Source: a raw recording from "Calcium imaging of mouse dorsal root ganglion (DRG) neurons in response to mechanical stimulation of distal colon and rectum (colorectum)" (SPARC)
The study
The authors remove mouse colorectum with its spinal nerves and DRGs (T12 to S1), keep them in 32–34°C Krebs solution, stimulate the colorectum mechanically (distension, mucosal shear) and then chemically, and image one whole ganglion at a time to characterise and locate colorectal sensory neurons.

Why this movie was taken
It is one of many recordings collected to test the responses of individual neurons, and was not chosen for what it shows. It films the T13 DRG of mouse 20200110 (male, 14.8 weeks, saline group), live and still connected to the colorectum. VGLUT2 sensory neurons express GCaMP6f (brighter when calcium rises); widefield. The stimulus, read from the file name, is fluid flow along the colorectal lining (20–30 ml/min in the record); its onset is not recorded. Top: fluorescence, reduced in size. Bottom: same field, aligned, each spot's rise over baseline relative to its surroundings (black none, white 4%), lightly smoothed. It hides field-wide changes; focus shifts, movement or debris can light it up, and rings or crescents are probably dust. 175 frames, 0–34.8 s, one kept in 12, so brief events can be missed. Scale not recorded; the record's frame rate does not fit this file. Only a small share of a ganglion's neurons serve the colon.

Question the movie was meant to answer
Does calcium change in any T13 neurons during mucosal shear of the colorectum, and if so where and when?

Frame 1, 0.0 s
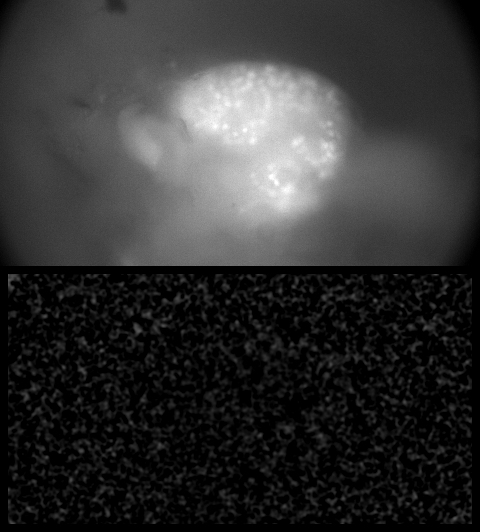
The T13 ganglion holds the cell bodies of spinal sensory neurons, each sending one axon branch to the periphery and another toward the spinal cord. Those that serve the colorectum carry mechanosensitive endings in its wall. Flow along the lining should deform the endings and open mechanically gated channels; if the depolarisation is large enough, spikes travel to the ganglion and can invade the soma, where voltage-gated channels admit calcium and GCaMP6f brightens. In other work, GCaMP6f rises within a fraction of a second and decays more slowly, so a responding neuron should appear as a soma-sized spot that flares and fades. Few such spots are expected, because most T13 neurons probably innervate skin, muscle or other viscera.

At this moment the neurons appear to be at rest. Rounded somata crowd the ganglion's upper rim and form clusters at its right and lower edges, and the smoother zone between them probably contains axon bundles or out-of-focus cells. Their steady brightness reflects reporter level, resting calcium and depth, so a bright soma is not necessarily an active one. The rise-over-baseline map shows only fine-grained noise, with no soma standing out, but whether flow has begun is unknown.

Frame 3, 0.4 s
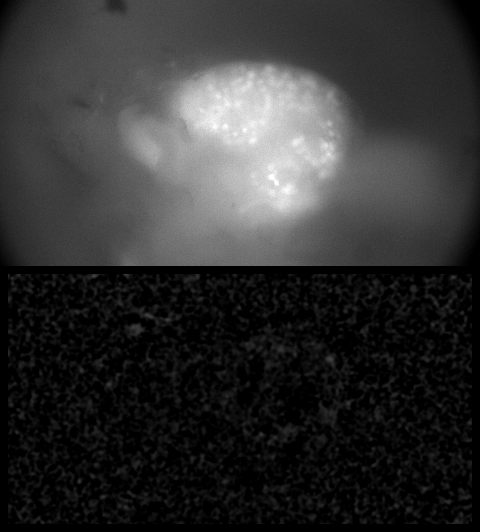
The T13 neurons remain essentially at rest, with no soma showing the steep, isolated flare expected from a burst of spikes. The rise-over-baseline map does carry faint structure over the ganglion's upper rim and right-hand cell cluster, including a weak spot at the upper right edge where somata lie. These rises are barely above the noise and spread over many cells at once, so a slight shift in tissue or focus explains them better than calcium entry into one neuron; a small rise in the edge soma cannot be excluded yet.

The most distinct patch lies outside the ganglion, in the tissue beyond its left end. It was already faintly present at the start and has not grown clearly, so it is probably moving tissue or debris rather than a sensory neuron. If flow has begun, it has not yet driven a detectable somatic response here.

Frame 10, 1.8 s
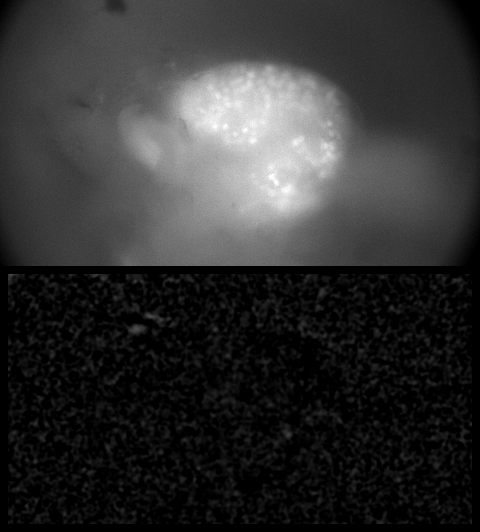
The T13 neurons still show no clear calcium response. The weak rises over the upper rim and right-hand cluster lasted to about 0.8 s, then faded together by 1.8 s, and the spot at the upper right edge, left open as a possible small response, faded with them. GCaMP6f can decay on this timescale, but so many neurons falling in step, without any individual flare, fits a small shift of tissue or focus better than separate spike bursts.

One faint, roughly soma-sized spot is now present at the upper edge of the lower cluster, visible since about 1.6 s. It barely exceeds the noise, so it could be the start of calcium entry into one neuron or residual movement beside very bright somata; a real response should grow or decay with its own time course.

Outside the ganglion, the persistent patch has resolved into two short streaks, a shape that suggests shifting tissue or fibres rather than a neuron.

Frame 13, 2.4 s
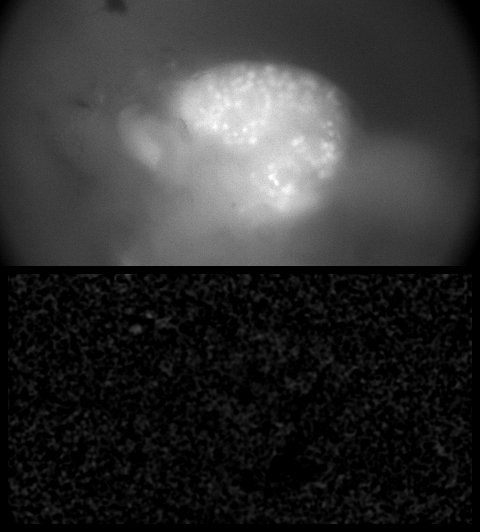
The T13 neurons remain without a detectable calcium response. The soma-sized spot at the upper edge of the lower cluster, which might have been the start of calcium entry, weakened by 2.0 s and no longer stands out from the noise at 2.4 s. GCaMP6f could decay that quickly after a spike or two, but the spot never rose clearly above the noise, so it does not count as a response.

Instead, whole groups of cells drift together: the lower cluster now sits slightly below its surroundings while the upper ganglion has regained a faint, diffuse rise. Neurons firing independently would be unlikely to change by region like this, so a slight tilt or focus shift of the ganglion is the likelier cause. Beyond its left end, the two streaks have broken into small, weak spots, which again suggests moving tissue or debris.

If shear has started, any colonic afferents here are silent, firing too little to detect, or out of focus.

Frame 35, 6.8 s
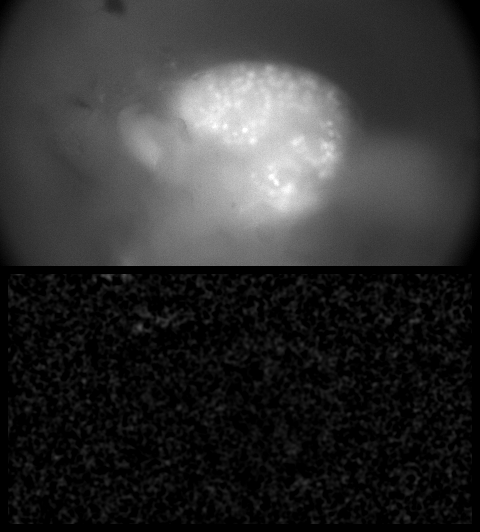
One T13 neuron, between the lower and right-hand soma clusters, may have fired briefly while the others stayed quiet. A faint oblique streak has come and gone there since 3.2 s, but at its upper end a compact, soma-sized spot appears at 4.6 s, peaks near 5.2 s at almost 2% above its surroundings, and is gone by 6.8 s. Calcium admitted by a few spikes and then cleared would look like this; in lumbosacral DRG somata GCaMP6f returns to baseline within 1–2 s (PMC6513768). The rise exceeds the fluctuations elsewhere in the ganglion and starts before the tissue moves strongly, which favours calcium. The broader streak beside bright somata fits slight displacement better, so some contribution from movement remains possible.

The lower cluster's dip has evened out and the diffuse rise over the upper ganglion has faded, as expected of drift. Beyond the ganglion, the tissue around a dark particle begins to jerk, at 5.6 and again at 6.6 s. Whether this reflects flow along the colon is unknown, so the neuron's brief signal cannot be attributed to shear.

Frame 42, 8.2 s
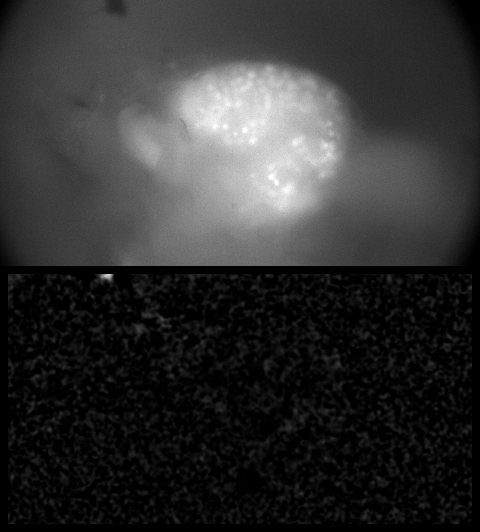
The neuron that may have fired around 5 s has not clearly fired again, and the only strong change now lies outside the ganglion. At the edge of the dark particle in the surrounding tissue, a patch brightens at 7.0–7.2 s, nearly vanishes by 7.6–7.8 s and returns at 8.0–8.2 s. The nearby streaks beyond the ganglion's left end strengthen and weaken roughly in step. Separate structures changing together, one of them against a particle's edge, point to the tissue rocking to and fro. Perfusion, the flow stimulus or gut contractions tugging on the nerves could cause this, but the movie does not show which.

A faint, diffuse streak shows at 7.2 and 8.2 s just below that neuron's position, both times while this movement is evident. It is broader than a soma and does not coincide with the compact spot, so displacement of bright somata is likelier than a second burst. Another faint rise at the lower margin of the upper soma field stays near the noise.

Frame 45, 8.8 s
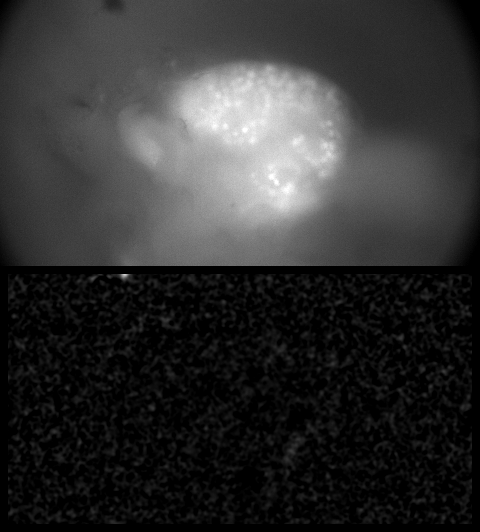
The T13 neurons give no identifiable calcium response over this interval, which strengthens the case for movement. The patch beside the dark particle outside the ganglion disappears by 8.4 s, then returns on the particle's opposite edge at 8.6 s and brightens by 8.8 s. A swing to one side uncovers one edge and the return swing uncovers the other, so the surrounding tissue has reversed direction within about half a second.

Within the ganglion, the diffuse streak between the lower and right-hand clusters lingers at 8.4 s and has largely faded by 8.6 s. At 8.8 s a faint oblique streak lies nearer the upper right side of the lower cluster. Calcium entering one soma should brighten a fixed, rounded spot, as the candidate near 5 s did, whereas this rise changes place and shape as the tissue reverses. Slight displacement of bright somata is therefore likelier than firing here, although a weak response in a neighbouring neuron cannot be excluded.

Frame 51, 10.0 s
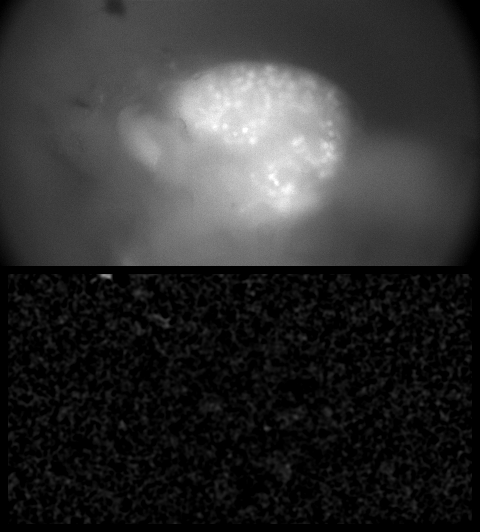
A T13 neuron at the upper left edge of the lower cluster may be starting to fire. A tiny spot appears there by 9.6 s and holds its place to 10.0 s, more than 1% above its surroundings, while the surrounding tissue swings both ways. A fixed spot that ignores the swing fits a small calcium load in one soma better than displacement. A brief spot at the upper rim around 9.8 s is too close to the noise to count.

The surrounding tissue meanwhile rocks rhythmically. The patch at the dark particle switches from one edge to the other by 9.0 s, vanishes at 9.4 s, reappears on the first edge at 9.6 s and switches again by 9.8–10.0 s, giving a cycle of roughly 0.8–1 s. The tissue is ex vivo, so heartbeat and breathing are excluded. Pulsatile perfusion or flow is my best guess, since colonic contractions are usually slower, but sparse sampling could disguise a faster vibration. The ganglion shares this rhythm, shifting slightly with each swing, so the oblique streak beside the lower cluster, present at 8.8 and again at 9.6 s, is probably movement of bright somata.

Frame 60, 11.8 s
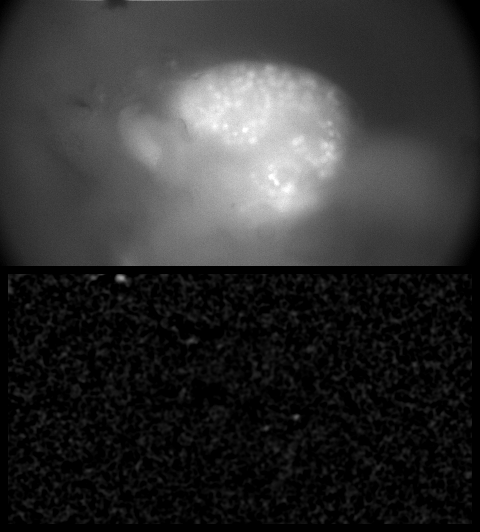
Two neighbouring spots beside the inner margin of the right-hand cluster give the best evidence so far of calcium entering individual T13 neurons. Both rise weakly during the preceding second. The first is clear at 10.6–10.8 s, weakens by 11.2 s and is lost by 11.6 s. The second builds more slowly, is brightest around 11.2–11.4 s and remains, dimmer, at 11.8 s. It lies exactly where the brief spot appeared near 5 s, so the same neuron has probably fired twice. Both hold their positions while the patch at the dark particle switches edges, so they do not simply follow the rocking.

Their overlapping starts but different peaks and durations suggest two adjacent neurons, one firing a short run and the other continuing. The rises are small, roughly 1% in the first and 2–2.5% in the second, as expected for a few spikes or for somata blurred by out-of-focus light; slow tissue shift is still possible. The neuron at the lower cluster's upper left edge also stays raised, at about 1.5%, without moving. Without a known flow onset, these signals cannot yet be attributed to shear.

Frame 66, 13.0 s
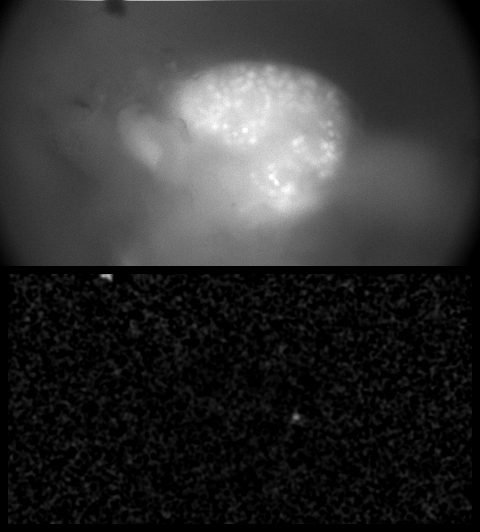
One T13 neuron beside the inner margin of the right-hand cluster probably keeps firing, or fires again. The second of the two neighbouring spots, dimming at 11.8 s, strengthens by 12.2 s, dips around 12.6 s and is bright and rounded at 13.0 s, without moving. It has stayed raised for over two seconds, as expected if new spikes admit calcium before the last load is removed. Its neighbour does not clearly return, which argues against a shift of the whole cluster.

The dips and peaks partly match the rocking at the dark particle, so movement may modulate the signal, but the spot persists through the swing. A slow local focus change remains possible. The neuron at the lower cluster's upper left edge behaves differently: its spot declines from about 12.2 s and is lost by 13.0 s, so its calcium is probably being cleared just as its neighbour's peaks again. Sustained firing would suit a mechanosensitive afferent under steady flow, but spontaneous activity is equally possible.

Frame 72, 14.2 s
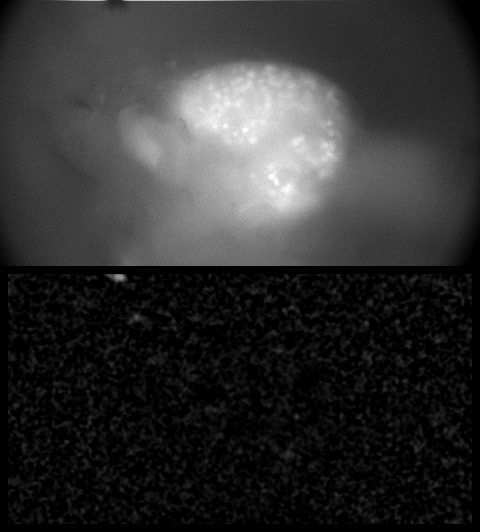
The active neuron beside the inner margin of the right-hand cluster is probably slowing its firing, so that calcium is pumped out of the cytosol and into stores faster than it enters. Its spot is still bright at 13.2 s, dims in place through 13.4–13.8 s and is faint, but not quite gone, by 14.2 s, when its signal is down to roughly half of its peak or less. In lumbosacral DRG somata GCaMP6f returns to baseline within 1–2 s of spiking (PMC6513768), so an incomplete fade after a second fits either clearance still in progress or a few late spikes.

This decline strengthens the case for calcium: the patch at the dark particle changes edges by 13.4 s, returns by 13.6 s and changes again by 14.2 s, yet the spot keeps falling. The rocking can therefore account for little of this fade, although slow focus drift remains possible. The neighbouring neuron stays quiet, and a faint blur over the lower cluster at 14.2 s is too weak to count. Adaptation to continuing flow, flow ending, or a spontaneous burst finishing would look the same.

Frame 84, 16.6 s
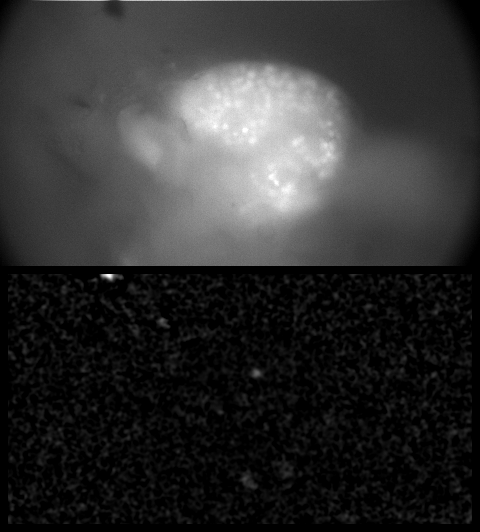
A neuron within the upper soma field has probably begun to fire, letting calcium into its soma. Its rounded, isolated spot is barely detectable at 16.2 s and clear in the same place by 16.6 s. A rise within about half a second suits spike-driven calcium entry. However, at 16.6 s the surrounding tissue is also displaced, with the dark particle farther into view and spots and streaks again beyond the ganglion's left end. The neighbouring bright somata show no matching change, which favours calcium, but persistence through the next swings would be the better test.

The neuron at the lower cluster's upper left edge shows faintly again around 15.8 s, in the place where it was raised from 9.6 to 12.4 s, so it may be resuming activity. At the ganglion's lower margin, a softer spot has built slowly since about 15.0 s while the particle patch switched edges. It may be an out-of-focus neuron firing at a low rate, or local focus drift. The diffuse rise beside it slides down across the lower cluster, so movement is likelier there. The pair beside the right-hand cluster has sunk into the noise; a link to shear remains untested.

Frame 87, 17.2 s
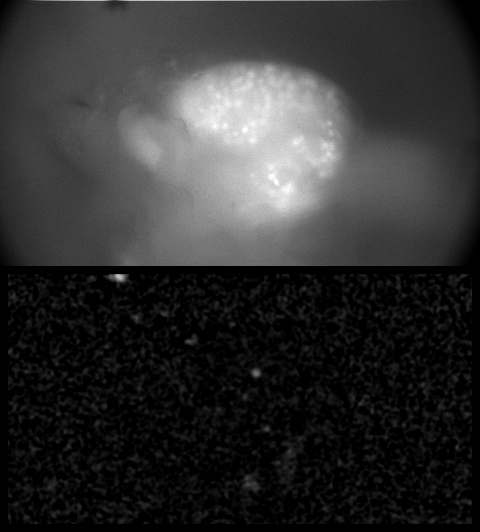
The neuron in the upper soma field is probably still firing, because its calcium stays high through the test left open at 16.6 s. The surrounding tissue swings over, with the patch at the dark particle weakening at 17.0 s and returning on the opposite edge by 17.2 s, yet the neuron's spot stays fixed, rounded and, if anything, slightly brighter. Rocking therefore explains little of it. About a second after first becoming detectable it shows no decay, which suggests that repeated spikes keep admitting calcium as fast as it is cleared; a slow local focus change remains possible.

The tiny spot at the lower cluster's upper left edge is distinct from 17.0 s, at the position where it showed earlier. It does not follow the swing, so it probably is the same neuron, firing weakly. The softer spot at the ganglion's lower margin persists without growing, so it could be a deep, weakly active neuron or drift. The rise over the lower cluster stretches into a diffuse streak as the tissue swings, again suggesting movement. Whether shear drives either neuron is still unknown.

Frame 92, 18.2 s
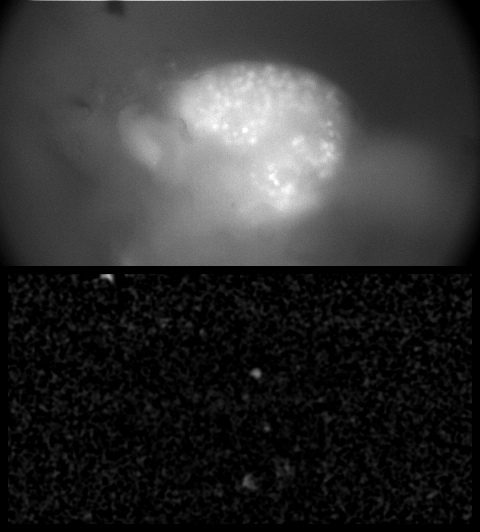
The neuron in the upper soma field is probably still firing, with spike-driven calcium entry roughly balancing clearance. About two seconds after it emerged, its spot remains compact and fixed, and is as bright as at 17.2 s or slightly brighter. It holds steady while the patch at the dark particle crosses from one edge to the other, so rocking is an even poorer explanation; slow focus drift is not excluded.

The smaller neuron at the lower cluster's upper left edge stays in place from 17.2 to 18.2 s through the reversal, and is gradually brightening to about 2% above its surroundings. Weak firing, or a soma lying deeper, would explain its modest size. The softer spot at the ganglion's lower margin also persists, without the fast rise of a burst. By contrast, the streak over the lower cluster shrinks to a diffuse patch as the tissue swings, again fitting movement. Sustained firing would suit a slowly adapting afferent under flow, but ongoing spontaneous activity would look the same.

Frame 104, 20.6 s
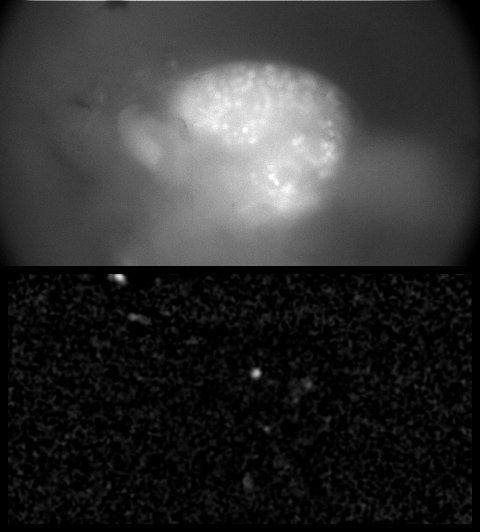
The neuron in the upper soma field probably keeps firing, since its calcium has now stayed raised for over four seconds, longer than GCaMP6f needs to recover after spiking. Its spot stays compact and fixed, and is slightly brighter at 18.6 s and again by 20.6 s than at 18.2 s, while the tissue at the dark particle keeps shifting. A plateau like this suits repeated spikes topping up calcium as it is cleared, although slow drift is not excluded.

The small neuron at the lower cluster's upper left edge is also active: its spot is rounded and in place from 18.6 s, peaks near 19.2–19.4 s, then dims by 20.6 s as the first persists. The softer lower-margin spot also weakens, and the blur over the lower cluster nearly disappears, fitting drift. A diffuse rise near the right-hand cluster's upper margin by 20.6 s is too broad to assign to one soma. Prolonged firing in so few cells would suit colonic afferents, but shear remains unproven as the cause.

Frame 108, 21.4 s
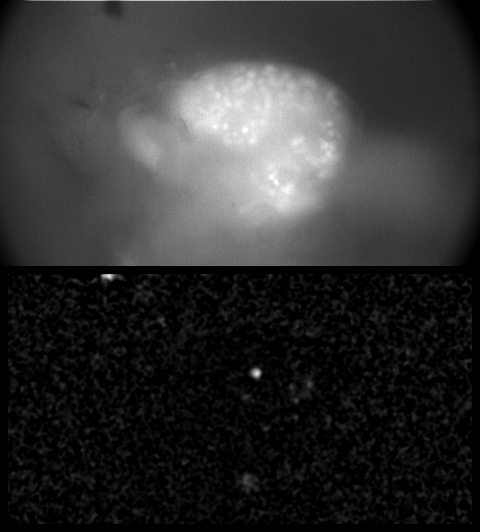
The neuron in the upper soma field probably keeps firing, and briefly faster, because its raised signal has lasted about five seconds and climbs further. Its spot stays compact and fixed, rises from 20.6 s to a peak near 21.0–21.2 s, about 5% above its surroundings, and eases slightly by 21.4 s. Meanwhile the dark particle swings out of view at 21.2 s and back by 21.4 s without a matching change in the neuron, so tissue displacement again explains little of the signal, although slow focus drift remains possible.

The smaller neuron at the lower cluster's upper left edge is weakening but still faintly visible at 21.4 s, so its calcium is being cleared while the first neuron's stays high, as expected of cells firing independently. The rise near the right-hand cluster's upper margin breaks into weak, scattered spots, and the lower-margin patch becomes broader and irregular; neither behaves like one soma filling with calcium. The steady neuron still cannot be tied to shear.

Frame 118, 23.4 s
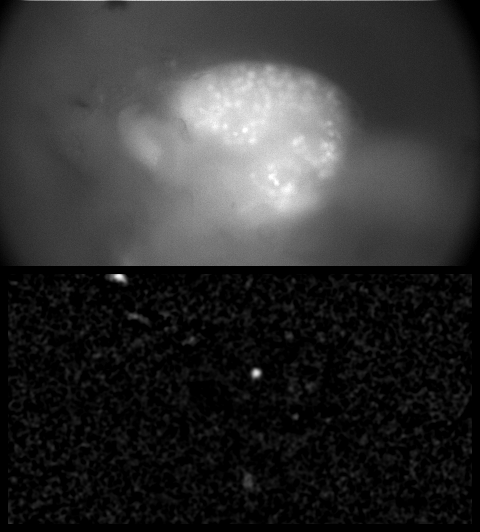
The neuron in the upper soma field has probably now fired for about seven seconds, with a slackening and recovery. Its spot stays compact and fixed, dims by roughly a quarter by 22.0–22.4 s and is bright again at 23.4 s. Calcium would sag like this if the spike rate dipped and then rose. Tissue displacement explains it poorly: streaks beyond the ganglion's left end are present at 22.0 s, when the neuron is dimmer, and again at 23.4 s, when it is brighter.

A small spot beside the inner margin of the right-hand cluster holds its place from about 21.6 to 23.4 s, about 2% above its surroundings. It lies exactly where the longer-lasting member of the earlier pair lay, and where the brief spot near 5 s appeared, so the same neuron has probably resumed firing. The neuron at the lower cluster's upper left edge has meanwhile sunk into the noise by about 22.6 s. The lower-margin patch remains soft and burst-free, so a deep cell or drift is still possible. Prolonged or repeated activity suits slowly adapting afferents, but spontaneously active cells would look the same.

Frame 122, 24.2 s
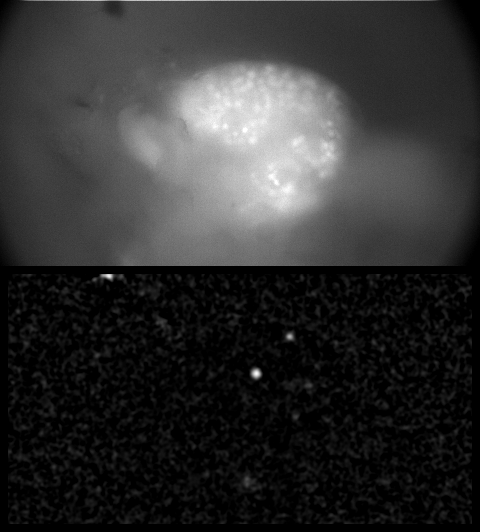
Another neuron, near the upper rim of the ganglion, has probably begun firing while the one in the upper soma field stays active. Its small, rounded spot is barely above noise at 23.4 s, then strengthens in place through 23.6 and 23.8 s and is distinct at 24.0–24.2 s. A climb over more than half a second suits calcium building up from several spikes better than a single spike's abrupt rise. Bright rim somata are vulnerable to movement, but neighbouring cells show no matching change and the spot grows steadily while the patch at the dark particle shifts and reshapes.

The upper-field neuron holds its plateau, now about eight seconds long. A start some seven seconds later would fit afferents with different thresholds or receptive fields along the colon, but also independent spontaneously active cells. The recurring neuron beside the right-hand cluster's inner margin stays weakly raised, dipping only a little, so its activity probably continues at a low rate.

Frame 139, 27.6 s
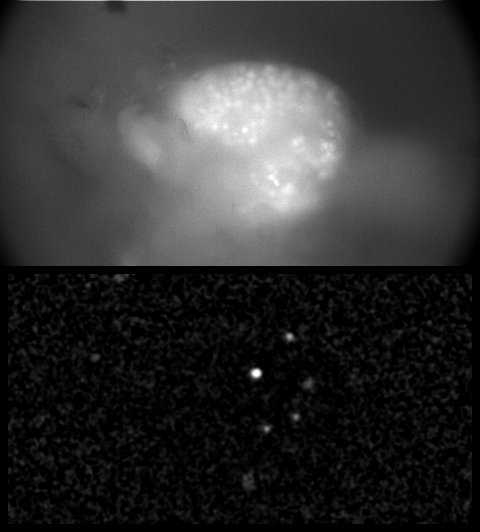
The T13 neurons stay active as the rhythmic rocking of the preparation stops. The last clear swings come at 24.8 and 25.4 s; by about 25.8 s the ganglion and the tissue at the dark particle have settled and the particle patch fades. Spots produced by rocking should have vanished with it. Instead the upper-field neuron, its calcium raised for about eleven seconds, grows brighter than at 24.2 s, reaching about 7% above its surroundings, beyond what the rise map can display. The rim neuron dips at 24.8 and 26.4 s but recovers each time, as irregular spiking would produce.

Two smaller neurons have also strengthened. The one at the lower cluster's upper left edge reappears in its earlier place by 25.4 s and persists, and the recurring one beside the right-hand cluster's inner margin is brighter by 26.4 s. Slow focus drift could still lift several spots together. If the rocking came from pulsing flow, which is only a guess, the firing has outlasted it by about two seconds so far; gradual recruitment is another possibility. The softer patches remain too broad to assign to single somata.

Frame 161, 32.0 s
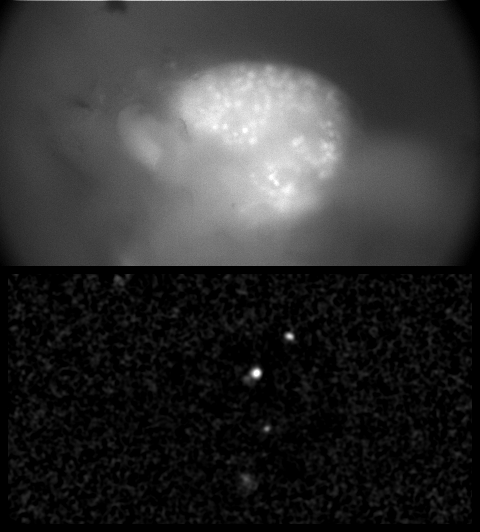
The active neurons are now diverging. The upper-soma-field neuron probably keeps firing, its calcium raised for nearly sixteen seconds and holding at six to seven percent above its surroundings. The rim neuron slackens, fading to a weak spot by 30.6 s, then recovers by 31.2 s and is brighter at 32.0 s than at 27.6 s, as a fresh run of spikes would produce; with the rocking over, movement explains these swings poorly.

By contrast, the recurring neuron beside the right-hand cluster's inner margin fades from 28.4 s and is lost by 30.6 s. This takes about two seconds, at the slow end of GCaMP6f recovery, so its firing probably tapered off rather than stopping abruptly. The lower-cluster neuron persists, slightly dimmer. Just above the soft lower-margin patch, a small new spot rises from about 29.6 s, peaks near 30.2–30.4 s and fades by about 31.6 s, perhaps one more neuron firing briefly. These opposing time courses make a shared focus drift less likely, and also weaken the idea of gradual recruitment.

A faint shoulder beside the upper-field neuron at 32.0 s could be a neighbour starting to fire or slight displacement. Different adaptation to flow, or independent spontaneous firing, remains possible.

